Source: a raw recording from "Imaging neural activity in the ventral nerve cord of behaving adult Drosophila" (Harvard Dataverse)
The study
The authors open the dorsal thorax of adult flies to record nerve cord neurons by two-photon microscopy while the tethered animal can move its legs on an air-supported ball.

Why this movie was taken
It is one whole trial from a collection made to assess the functional properties of the DNa01 descending neuron pair (split-GAL4 SS00731); it was not chosen for its content. Left: x-z cross-section of the neck connective, 0.145 µm/px horizontally; vertical is depth, scale unknown, spots elongated by the optics. Cyan, GCaMP6s (calcium); red, tdTomato (activity-independent); white, both. Spots are not individually identified and may include other axons; the fly's left and right are unrecorded. Changes shared by both colours suggest tissue motion, which is not corrected. Right: infrared side view, one snapshot per frame, with computed yellow tint on pixels that moved; black where video is missing (it covers 1.5-235.5 s). Steps and walking direction are not resolved. 325 frames, 0.727 s apart, each a smoothed mean of 2 scans. Air puffs at 79.9, 82.9, 163.0, 165.9, 221.0 and 222.1 s; no control group.

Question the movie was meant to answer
Does calcium in these axons change in relation to the fly's behaviour, and do the axons behave alike or differently?

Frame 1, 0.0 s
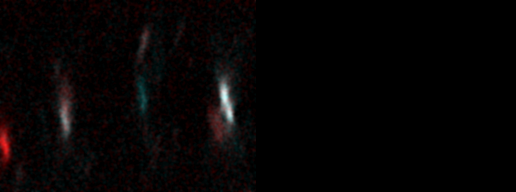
The neck connective is the fly's cable between brain and ventral nerve cord, and here it is cut optically in cross-section, so each spot is an axon, or a few, running through the plane. DNa01 is a pair of descending neurons, one per brain hemisphere, whose axons carry commands to the leg circuits; other work links them to steering during walking. When an axon fires, calcium enters through voltage-gated channels and GCaMP6s brightens, rising and fading slowly enough to blend individual spikes. tdTomato in the same cells does not follow activity, so a GCaMP6s rise without a matching tdTomato rise suggests firing rather than tissue movement. The trial asks whether such rises accompany movement, spontaneous or after air puffs, and whether the two sides differ.

At the start, one lateral axon carries strong GCaMP6s and tdTomato, with a mostly tdTomato profile beside it. A dimmer process on the opposite side carries both and is possibly its DNa01 partner. A medial process is mainly GCaMP6s, with a fainter double-labelled one above it, and the outermost profile is almost purely tdTomato. These differences may reflect reporter expression or focus as much as activity; one frame gives no baseline. Behaviour is unknown because the video has not begun.

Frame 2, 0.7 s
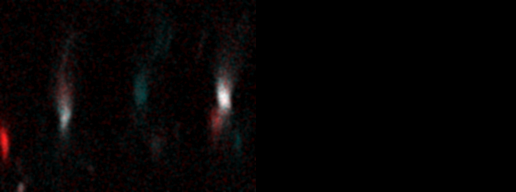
The connective has probably shifted or deformed under the imaging plane, and nothing here requires an axon to have fired. The brightest lateral axon has gone from a long, slanted profile to a shorter, broader one, and its tdTomato has risen relative to its GCaMP6s. A calcium rise would do the opposite. Its mostly tdTomato neighbour also looks sharper. The faint double-labelled profile above the medial process has given way to a weak, displaced GCaMP6s haze, while small profiles show up near the lower edges on both sides. Axons slipping in and out of the scanned slice would explain this mix.

The medial GCaMP6s process is broader but not clearly brighter, and the possible partner axon keeps a similar brightness, so neither shows a convincing calcium change. Leg or body movement could have pulled on the cord, as could gut or muscle contractions, but the behaviour video has not started. From here on, brightness changes should be judged against tdTomato.

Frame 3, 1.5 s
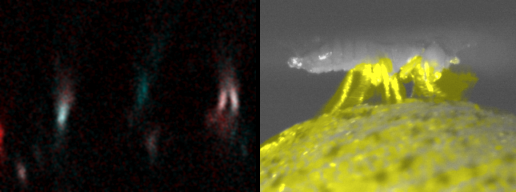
The two lateral axons have probably begun to change calcium in opposite directions while the fly moves its legs. Over these first three frames the brightest axon's GCaMP6s has fallen by about a third relative to its tdTomato, while its possible partner's has risen by about a third. Total tdTomato stays within roughly a tenth of its starting level in both, so slipping out of the slice does not easily explain a fall on one side and a rise on the other. Three frames of one trend are still thin evidence.

In the first video frame, motion marks nearly all the visible legs and most of the ball surface, so the fly is probably walking or pushing at the ball. No puff has been delivered, so this activity is spontaneous; behaviour before now was not recorded.

The brightest axon has also resolved into two narrow parallel profiles. These could be two neighbouring neurites, or one axon displaced between the two averaged scans, though the other profiles are not doubled. The outermost tdTomato profile slides toward the field edge, so the connective is still shifting, probably tugged by leg effort.

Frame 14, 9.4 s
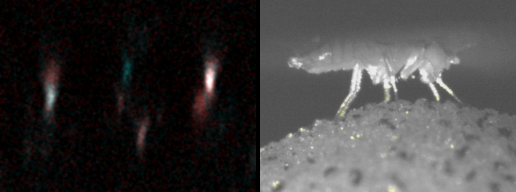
The two lateral axons probably carried opposite calcium changes during a single bout of leg movement that had ended by 9.4 s. Between 1.5 and 4.4 s the brightest axon became strongly tdTomato-dominated while its possible partner stayed GCaMP6s-rich. By 5.8-6.5 s the brightest axon had regained strong GCaMP6s without a comparable rise in tdTomato, while the partner's GCaMP6s fell to about half its earlier ratio by 7.3-8.0 s. If these are the DNa01 pair, the shift from one side to the other would fit a change in steering drive, but turning is not resolved here.

At 9.4 s the legs are almost still. The brightest axon still shows GCaMP6s but has already lost about a quarter of its ratio since 8.0 s, so its calcium may be falling as walking stops, with slow indicator decay prolonging the signal. The partner has partly recovered instead, so the two do not share one time course.

The profiles are compact now that the legs are still, supporting leg effort as a source of tissue motion. The doublet in the brightest axon merges and reappears, and the partner also splits at 8.0 s, so one axon displaced between scans is likelier than two neurites.

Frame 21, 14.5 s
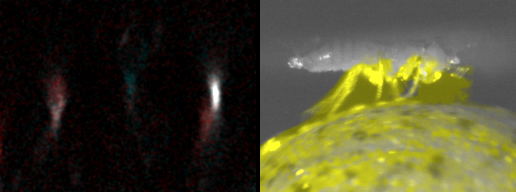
The fly began a second spontaneous bout of leg movement after a pause of about a second, and the two lateral axons again diverged. The brightest axon's GCaMP6s fell across the pause, from 8.7 to 10.2 s, rather than because the bout began. Movement involved most of the legs and the ball from 10.9 s, with no puff; the axon stayed low until 12.4 s, then gained GCaMP6s from 13.1 s and was strongly white by 14.5 s. Its possible partner fluctuated, peaking near 12.4 s, and had turned mostly tdTomato by 14.5 s.

Calcium therefore probably fell in the brightest axon as walking stopped and rose again two to three seconds into the next bout, while it declined in the partner. A lateralised command such as steering would fit the divergence better than a shared "moving" signal alone, but turning is not resolved and saturation may hide tdTomato in the brightest axon. The medial GCaMP6s process shows no clear rise.

Tissue motion returned with leg effort: profiles tilt at 11.6 s, and the brightest axon appears doubled at 13.8 s but single again at 14.5 s, supporting displacement of one axon.

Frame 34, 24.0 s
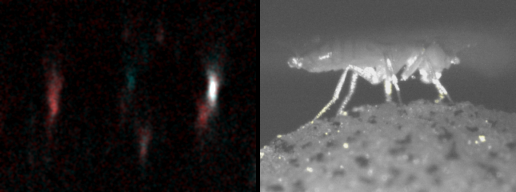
The two lateral axons again carried opposing calcium changes, this time within one continuous bout of leg movement. From 16.7 to 18.9 s the possible partner regained GCaMP6s, most clearly in its lower part, while the brightest axon's ratio dipped by about a fifth at 17.4-18.2 s. From 19.6 s this reversed: GCaMP6s strengthened in the brightest axon and drained from the partner by 22.5 s, with the legs still moving. This fits a drive alternating between sides, such as steering, better than a shared walking signal, though blurring of the doubled brightest axon may explain some of its dimming.

By 24.0 s the legs have only just become still. The brightest axon keeps strong GCaMP6s, although its ratio has slipped by more than a tenth since 22.5 s; within a second of stopping, slow indicator decay is enough to explain the remaining signal. The partner is almost purely tdTomato, so its GCaMP6s-rich state at 9.4 s was not a fixed resting state.

A double-labelled profile below the medial process, visible from 16.0 s, persists at rest, so the connective probably settled in a slightly different position.

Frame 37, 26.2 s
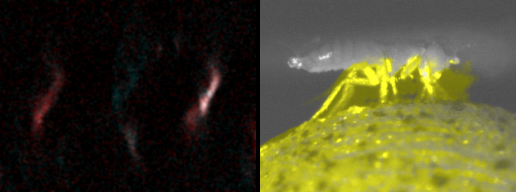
The brightest axon lost calcium while the fly stood still, and it was already recovering as the third spontaneous bout began. Its GCaMP6s fell steadily relative to tdTomato from 24.0 s through 24.7 s, with the legs still, to a low at 25.4 s, when the legs had only begun to stir and the ball had barely turned. The ratio dropped by more than a third in about 1.5 s, as expected if firing slowed with the stop and the indicator then decayed. At 26.2 s motion marks nearly all the legs and much of the ball, and the axon, though still tdTomato-weighted, has gained slightly. The dip is therefore better linked to the pause than to movement onset, as at 9-10 s.

The possible partner stays mostly tdTomato, falling a little further at rest, so there is no opposing rise this time.

At 26.2 s both lateral axons slant alike while the profile below the medial process slants the other way. The connective probably swung sideways and back as successive depths were scanned, so these shapes reflect tissue motion. The medial GCaMP6s process only becomes more diffuse.

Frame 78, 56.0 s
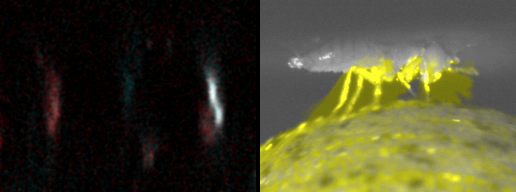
The brightest axon regained calcium within about two seconds of the third bout's start and stayed mostly high, but its possible partner broke this one-sided state with a strong rise near 42 s. GCaMP6s climbs in the brightest axon from 26.9 s and is fully high by 28.4 s, while the partner stays tdTomato-dominated to 40.0 s. From 40.7 s the partner's GCaMP6s climbs, more than doubling relative to tdTomato by 42.2 s, and fades to an intermediate level by about 45 s. Over the same seconds the brightest axon dips by about a fifth, then recovers. Opposite ratio changes are hard to blame on tissue motion and fit a drive that swings briefly toward the other side, such as steering, though turning is unresolved.

The fly pauses for under a second at 42.9 s and almost stops at 51.6 s. The partner's rise starts before the first pause, so it is not simply a consequence of it. The brightest axon dips only modestly around both pauses, probably because they are shorter than the indicator's decay.

The split at 36.3 s has GCaMP6s-rich parts on both sides and is gone by 40.7 s, fitting displacement of one axon. The medial process shows no clear rise.

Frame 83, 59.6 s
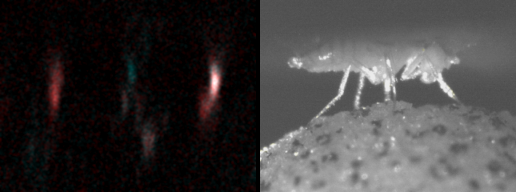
The fly ended its third spontaneous movement bout, and the brightest axon began losing calcium as it stopped. Legs and ball move vigorously through 57.4 s. At 58.1 s the ball has nearly stopped while a front leg is still raised forward; that leg comes down by 58.9 s, and the fly stands still at 59.6 s. The axon's GCaMP6s remains strong through the slowdown, then drops relative to tdTomato by more than a third between 58.1 and 59.6 s. Falling firing followed by slow indicator decay would fit, although overlap with its tdTomato-rich neighbour may exaggerate the change. The fall trails the stop by less than a second, as it did after 24.0 s.

The possible partner stays tdTomato-dominated and slips slightly lower, so this decline brings no opposing rise. At 58.1 s both lateral axons and the profile below the medial process double together, then become single again, strongly supporting displacement of the connective between averaged scans. The medial GCaMP6s process looks sharper at rest, which could simply reflect less motion blur.

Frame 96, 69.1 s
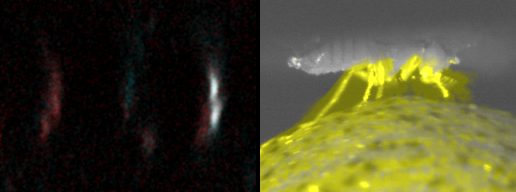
The brightest axon lost most of its elevated calcium while the fly stood still, then regained it in a fourth spontaneous movement bout, before any puff. GCaMP6s keeps falling relative to tdTomato over about 4 s, leaving the axon strongly tdTomato-dominated by 62.5 s. The profile is then compact and tdTomato remains bright, so the decline at 59.6 s was real rather than an overlap effect. It fits firing that stopped or slowed, followed by indicator decay over a few seconds.

Legs and ball are moving by 64.0 s, and the axon's ratio turns upward in that same frame, though it is still tdTomato-weighted. It then builds over about 2 s, reaching its high level by 66.1 s and staying there to 69.1 s. Calcium therefore starts to rise with the start of walking; the gradual build-up need not mean a later command, since slow indicator kinetics would also produce it.

The possible partner stays tdTomato-dominated throughout, so a shared walking signal or whole-connective motion cannot easily explain the rise; walking drive combined with a one-sided command such as steering could. The doubling at 66.1-67.6 s again fits tissue displacement, and the medial process shows no clear rise.

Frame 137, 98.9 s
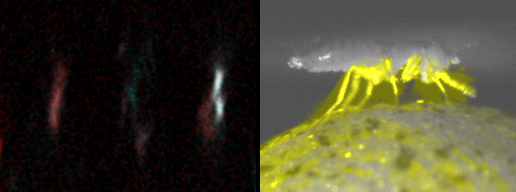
The possible partner axon gained calcium around the first two air puffs and stayed high for about 12 s, but it had already risen once without a puff. A smaller spontaneous rise appears at 74.9-77.1 s, during steady walking, and has faded by the first puff at 79.9 s. From 81.4 s the partner's GCaMP6s climbs again, doubling relative to tdTomato by 82.9 s, and it peaks near 92 s, most strongly in its lower part, before returning to tdTomato dominance by 98 s. The puffs may have evoked this directly or by changing how the fly walked, but rises of this size also occur without them.

The fly is already walking before the puffs, so they start no bout. It does check briefly at 82.9 s, as the second puff arrives: the ball nearly stops for one frame and turns again by 83.6 s. That could be a startle pause, although a similar check at 42.9 s had no puff.

The brightest axon is modestly lower at 82.9-84.3 s and near the partner's peak at 92.3 s, and fully high again as the partner fades. The axons therefore trade off by degree rather than strictly alternating, as a steering-like bias on top of a walking drive would produce; turning is unresolved. The medial process shows no clear puff response.

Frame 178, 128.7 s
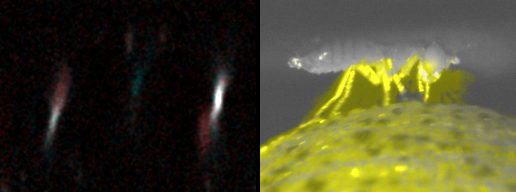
The possible partner axon rose and fell repeatedly while the fly walked on without a pause, and the brightest axon dipped when it did. The partner is mostly low, with a small rise near 109.8 s; it then climbs to a peak at 120.0-121.4 s, falls back by 123.6 s, and jumps again at 125.8-128.0 s, to about twice its low level, before starting to fade at 128.7 s. The brightest axon stays high for most of this time but loses up to about a quarter of its ratio at the two larger partner peaks, most clearly at 126.5 s, and has recovered by 128.7 s.

These rises come more than 35 s after the last puff, so puffs are not needed for them. Legs and ball move in every frame, so movement alone does not set either axon's level. Opposite swings within steady walking fit a bias passing between the two sides, such as steering, with turning unresolved. Because neither axon switches fully off, the exchange is graded rather than strict alternation.

The partner's upper part stays more tdTomato-rich than its lower part even in a single, undoubled profile, which could mean a separate, tdTomato-rich neurite there. The medial process shows no clear rise.

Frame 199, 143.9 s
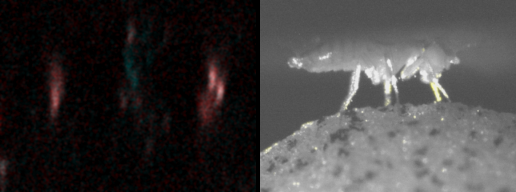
Both lateral axons lost calcium once the fly stopped walking or pushing the ball. Legs and ball move vigorously through 141.8 s and are nearly still in the next frame, at 142.5 s. The brightest axon is still high at 141.8 s and falls only from 142.5 s, to about half by 143.9 s, so the fall follows the stop. The drop includes both strands of its split profile at 143.9 s, so displacement alone is unlikely to explain it. It resembles the fall near 60 s and fits firing that ceased, followed by indicator decay. In other work, DNa01 and related steering neurons are hyperpolarised when a fly stops (PMC12279373).

The possible partner finished the rise begun before this interval, turning tdTomato-dominated by 131 s, and stayed low to intermediate while the fly walked on. It too declines from 142.5 s, by about a third by 143.9 s.

A walking-linked drive shared by both axons could therefore explain the fall, while the partner's lower level during walking still favours an additional one-sided component, such as steering. The medial GCaMP6s process persists at rest.

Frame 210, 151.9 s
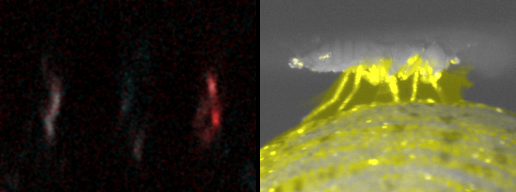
Both lateral axons sank to their lowest calcium during about 8 s of rest, and the possible partner then rose sharply at the start of a new movement bout, with no recent puff. At rest the GCaMP6s ratio decays in both, with a time constant of about 2 s, until the brightest axon is strongly tdTomato-dominated, as expected if firing had stopped and the indicator was decaying. The legs barely stir at 150.5 s; movement starts at 151.2 s, and by 151.9 s the partner's ratio has more than doubled, most clearly low down.

The brightest axon is still tdTomato-dominated at 151.9 s but has begun to climb, by about half from its minimum. With under 1.5 s of movement and a slow indicator, its low level does not show that walking fails to drive it. The faster partner rise fits a steering-like drive favouring one side at onset, though turning is unresolved. The partner's profile bends, so tissue motion may contribute.

The medial process is about a quarter brighter during this rest, but it has no tdTomato reference and the axons sit shifted in depth, so this need not be calcium. The profile below it vanishes at 146.8 s and returns by 148.3 s with the legs still, so something besides leg effort, perhaps gut or abdominal contractions, also shifts the connective.

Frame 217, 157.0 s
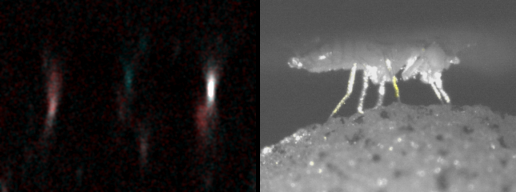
The brightest axon gained calcium steadily through this short spontaneous movement bout, joining its possible partner, which had risen first. At 151.9 s the brightest axon was tdTomato-dominated and the partner whitened; GCaMP6s then rose in every frame in the brightest axon, making its core white by 154.1 s and strongly so by 155.5-156.3 s. The partner eases back by perhaps a quarter over the same time but stays well above its resting level, so calcium did not simply pass from one side to the other. A walking drive reaching both axons, with the balance moving toward the brightest one, would fit; a steering-like bias could set that balance, but turning is unresolved. The steady climb over about 3.5 s could reflect accumulating firing, slow GCaMP6s kinetics, or both.

At 157.0 s the fly is almost still, for the first frame since the bout began, yet the brightest axon remains strongly white. This is too soon after stopping to show that firing outlasts the movement, because the indicator decays over seconds. The medial process shows no clear rise.

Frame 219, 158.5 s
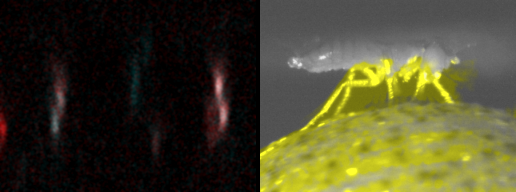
The brightest axon lost calcium during a pause of little more than a second, and the possible partner gained some as the fly began another spontaneous bout, before the third puff. The brightest axon was still strongly white at 157.0 s, the first still frame. By 157.7 s, when only a few legs stir and the ball is still, its ratio has fallen by about a quarter, and it is clearly tdTomato-weighted by 158.5 s, as legs and ball move vigorously. This matches the speed of its fall after earlier stops, so it probably reflects firing that slowed with the stop plus indicator decay, rather than an inhibition at movement onset.

The partner keeps a steadier level through the pause, and its lower part becomes GCaMP6s-rich at 158.5 s, much as at 151.9 s. A drive favouring this side as movement starts, such as steering, would fit, but turning is unresolved.

Most profiles shift the same way and the outermost tdTomato profile re-enters the field, so displacement may exaggerate the brightest axon's fall, but it explains the partner's gain less easily. The medial process shows no rise.

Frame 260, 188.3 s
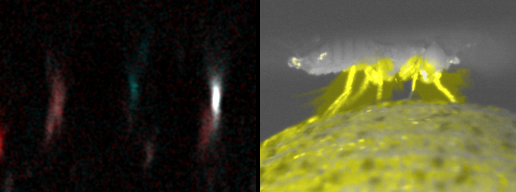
Both lateral axons fell as the fly stopped and rose again after it set off, and the bout began within a frame of the fourth puff. Walking continues to about 160 s, with the partner peaking at 159.2 s; the fly is still from 161.4 s, and GCaMP6s drains from both axons with a time constant of about 2 s. The third puff, at 163.0 s, finds the fly at rest: it stays still for the next 2 s and neither axon rises, so a puff alone need not drive them. Legs and ball start moving in the frame that contains the puff at 165.9 s, so that puff may have started the bout, although one coincidence cannot show it.

The brightest axon then climbs from its resting low to strongly white by 168.6 s and stays high. The possible partner rises modestly at first, peaks at 172.3 s, about 6 s after the puff, and declines in steps to tdTomato dominance by about 185 s. Changed walking, perhaps steering, is a plausible link, with turning unresolved. The axons can be high together, so strict alternation does not hold.

At 168.6 s both lateral axons and the medial process fork upward together, clear evidence of tissue displacement between scans. The medial process shows no clear rise.

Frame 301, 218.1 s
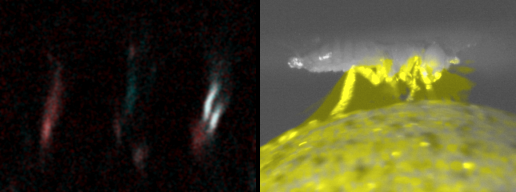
The brightest axon kept its calcium high through most of these 30 s of walking without a puff, while its possible partner rose three times. The partner gains a little at 192.7-194.1 s, rises strongly to a peak at 199.2 s, about double its low level and nearly as high as the peak near 172 s, and rises again at 212.3 s. It is tdTomato-dominated between these events and at 218.1 s. The brightest axon dips by a tenth or more at each, most clearly at 211-213 s, and is fully high again at 218.1 s, including both strands of its split profile. Opposite swings during walking fit a bias moving between sides, such as steering, with turning unresolved.

The fly slows at 210.1 s and almost stops at 210.8 s before walking on at 211.6 s. The brightest axon's dip and the partner's rise at 211-213 s follow that check, so a restart in a new direction is one possible cause. At 203.5 s, by contrast, the ball turns more slowly while the legs still move and the axon stays white, so its calcium does not track ball speed from moment to moment.

The outermost tdTomato profile leaves the field as a double-labelled spot appears above the medial process at 203.5 and 213.0 s, fitting a shift of the connective. The medial process shows no clear rise.

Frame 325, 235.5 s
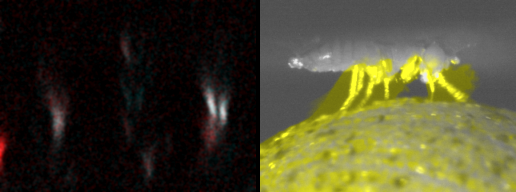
The possible partner axon gained calcium as the last puffs arrived and stayed raised, while the brightest axon at first stayed high and later dipped. The partner is tdTomato-dominated to 220.3 s, then jumps in the frame that contains the first puff, at 221.0 s, and peaks at 221.7 s. With frames of 0.7 s and synchrony known only to about a frame, this could be a rapid puff response or a rise that just preceded the puff; jumps this large occur in about one in twenty stretches of walking. It eases at 223-225 s, then rises again from 226 s to a second peak at 230.5 s, less easily tied to the puffs.

The brightest axon stays high through 229.0 s, then loses up to about a quarter of its ratio at 229.7-234.8 s, when the partner is highest, and has recovered by 235.5 s. Joint elevation followed by an opposed swing again fits a graded bias, such as steering, on top of a walking drive; turning remains unresolved.

Legs and ball move in every frame, so the puffs started no bout. Both lateral axons double at 223.9 and 226.8 s, and the outermost tdTomato profile re-enters by 235.5 s, so the connective is still shifting. The medial process shows no clear rise.

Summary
Descending axons carry brain commands through the neck connective to leg circuits. Firing admits calcium and brightens GCaMP6s, while tdTomato in the same axon serves as a reference against the tissue motion seen throughout. Two lateral axons, possibly the DNa01 pair, changed their GCaMP6s relative to a steady tdTomato in two ways; the medial process showed no consistent change with walking.

First, both followed walking and rest. During the three longest stops (59-63, 142.5-150.5 and 161-165 s) the brightest axon fell from about 0.86, its walking median, to 0.16-0.28, and the possible partner ended low too. The decline began as the fly stopped and usually had a time constant near 2 s. The brightest axon recovered within 2-4 s of each restart. Second, within walking they traded off. The partner rose repeatedly (near 3, 18, 42, 76, 82-95, 120, 126, 172, 199, 212, 221 and 230 s), and the brightest axon usually dipped as it did.

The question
Largely answered for walking versus rest: calcium in both axons is higher during leg movement and drains after it stops. Two other flies imaged the same way showed this in both lateral axons. The axons also behave differently. More than 5 s into walking, their ratios are anticorrelated (r = -0.64; no time-shifted comparison was as low), and this remains at -0.52 after allowing for axon position, tdTomato level and drift. It is graded, because both can be high together. DNa01 recordings elsewhere link right-left differences to steering (PMC12279373, PMC12778575), but turning is unresolved here, and the two other flies showed no such anticorrelation (r = -0.11 and 0.10). Puff effects stay undetermined: the partner rose around 79.9-82.9 and 221.0 s and a bout began at 165.9 s, but the 163.0 s puff evoked nothing visible and similar rises came without puffs. Axon identity and tissue motion limit certainty.

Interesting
1. A shared walking drive and an opposed side-to-side drive may add in the same axons: both fall at rest, yet they swing oppositely during walking. Fairly sure of the pattern here, unsure of its cause. Test: record ball rotation and speed, then ask whether the sum of the two axons follows walking and their difference follows turning, across flies.

2. At the 151.2 s onset the partner's ratio more than doubled within two frames while the brightest axon needed about 3.5 s, yet at 64.0 s only the brightest rose. Which side leads may reflect the first turn of each bout. Low confidence: few onsets and a slow indicator. Test: align faster imaging or electrophysiology to many onsets sorted by initial turn direction.

3. The partner's lower part swings more widely than its upper part, which stays tdTomato-rich but rises and falls in step. A quieter, tdTomato-rich neurite may lie there, as beside the brightest axon, with depth blur mixing the two. Low to moderate confidence. Test: label single cells stochastically and trace them through the connective, then image each separately with motion correction.

